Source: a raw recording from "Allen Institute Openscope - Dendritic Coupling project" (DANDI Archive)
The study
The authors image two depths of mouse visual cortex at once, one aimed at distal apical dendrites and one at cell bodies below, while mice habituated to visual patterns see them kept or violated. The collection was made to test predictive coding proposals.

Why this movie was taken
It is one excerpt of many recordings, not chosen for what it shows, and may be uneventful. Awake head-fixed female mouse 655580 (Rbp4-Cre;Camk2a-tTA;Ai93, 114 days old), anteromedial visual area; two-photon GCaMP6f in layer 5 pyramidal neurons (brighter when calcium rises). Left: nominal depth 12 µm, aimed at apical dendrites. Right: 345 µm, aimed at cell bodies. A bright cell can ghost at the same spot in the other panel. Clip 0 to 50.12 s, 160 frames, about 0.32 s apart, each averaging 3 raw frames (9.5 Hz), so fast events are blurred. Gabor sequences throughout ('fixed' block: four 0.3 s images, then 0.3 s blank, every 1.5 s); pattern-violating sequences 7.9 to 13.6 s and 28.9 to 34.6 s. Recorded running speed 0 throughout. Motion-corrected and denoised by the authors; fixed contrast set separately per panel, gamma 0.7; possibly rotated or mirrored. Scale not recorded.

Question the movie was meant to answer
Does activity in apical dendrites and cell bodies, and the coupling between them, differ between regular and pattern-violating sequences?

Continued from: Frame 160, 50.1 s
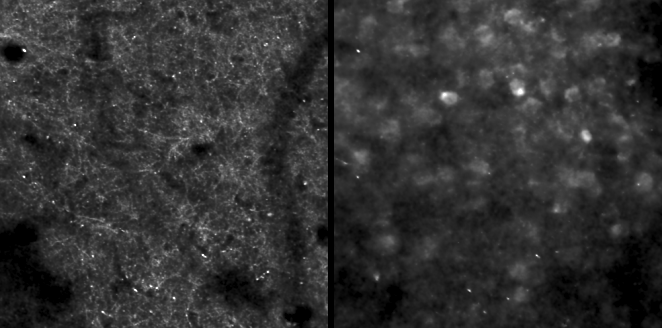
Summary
Layer 5 neurons fire from the soma, while apical tufts receive feedback. Back-propagating and dendritic spikes can link the two, admitting calcium that GCaMP6f reports. In this stationary mouse, activity was sparse and passed between cells instead of recruiting the whole population. Scattered tuft branches brightened at 1.6 s over a diffuse deep glow. Many somata then burst from 3.8 to 5.4 s, including the spotted cell at 4.7 s and two cells at the rim at 5.4 s, while tuft calcium reached its widest extent at 5.0 s. The top-edge dendrite and the patch below the top soma were active at 8.5 to 9.1 s. Later events were smaller: a two-armed branch with one soma at 16.7 s, a cell that burst twice (22.7 and 23.6 s), a bent branch at 27.1 to 27.4 s, an edge-soma burst at 28.7 s, an upper group at 29.6 to 30.6 s that partly repeated at 32.1 s, a forked branch at 41.9 s and a widespread tuft event with no visible soma at 44.4 s. The compact soma loaded calcium in steps from 45 to 47.9 s, then cleared it. Thin dendrites generally cleared faster than somata.

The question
This movie does not answer it. Bursts and strong tuft events occurred under regular images (1.6, 4.4 to 5.0, 16.7, 27.4, 41.9 and 44.4 s), so neither required a violation. Superficial activity was no more extensive during violating than regular sequences, here or in one other recording each from this mouse and another mouse. The upper somatic group was more active in the second violating block (29.6 to 30.6 and 32.1 s), but the same cells had grouped events around 3.5 to 4.4, 16, 18.9 and 26.8 s under regular images, and the top soma's rise at 29.6 s may precede the unexpected image. In other work in primary visual cortex, such differences emerged from many sequences tracked over days (PMC10860604). Coupling remains unmeasured because no branch was traced to a soma. Eight violating sequences are too few; a test needs many trials and identified soma–tuft pairs.

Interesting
First, coupling may depend on burst size. The low deep patch rose strongly at 1.9 s with many tuft branches, then again at 11.7 to 12.0 and 40.0 s to about 40% and 20% of that height while nearly all those branches stayed dark. If they are one cell, weak bursts failed to load the tuft, as reported for about 40% of somatic events in primary visual cortex (PMC6974354). The pairing is unproven; sparse labelling and tracing through depth would decide.

Second, the top-edge dendrite rose with the diffuse patch below the top soma in both of that patch's events (3.8 to 4.1 and 8.8 to 9.1 s), yet stayed dark while the top soma was bright at 12.3 s. The patch is the better candidate parent, with moderate confidence from two events; the same tracing would test it.

Third, the tuft event at 44.4 s had no visible soma. A parent outside the imaged plane is the simplest reading, because tuft events are rarely confined to dendrites in other work; a true dendritic event would need the parent soma imaged at the same time. Processes near the small vessel joined this event and also lit at 1.6, 5.0, 30.2 and 40.0 s with different deep cells, so tufts of several neurons probably overlap there.

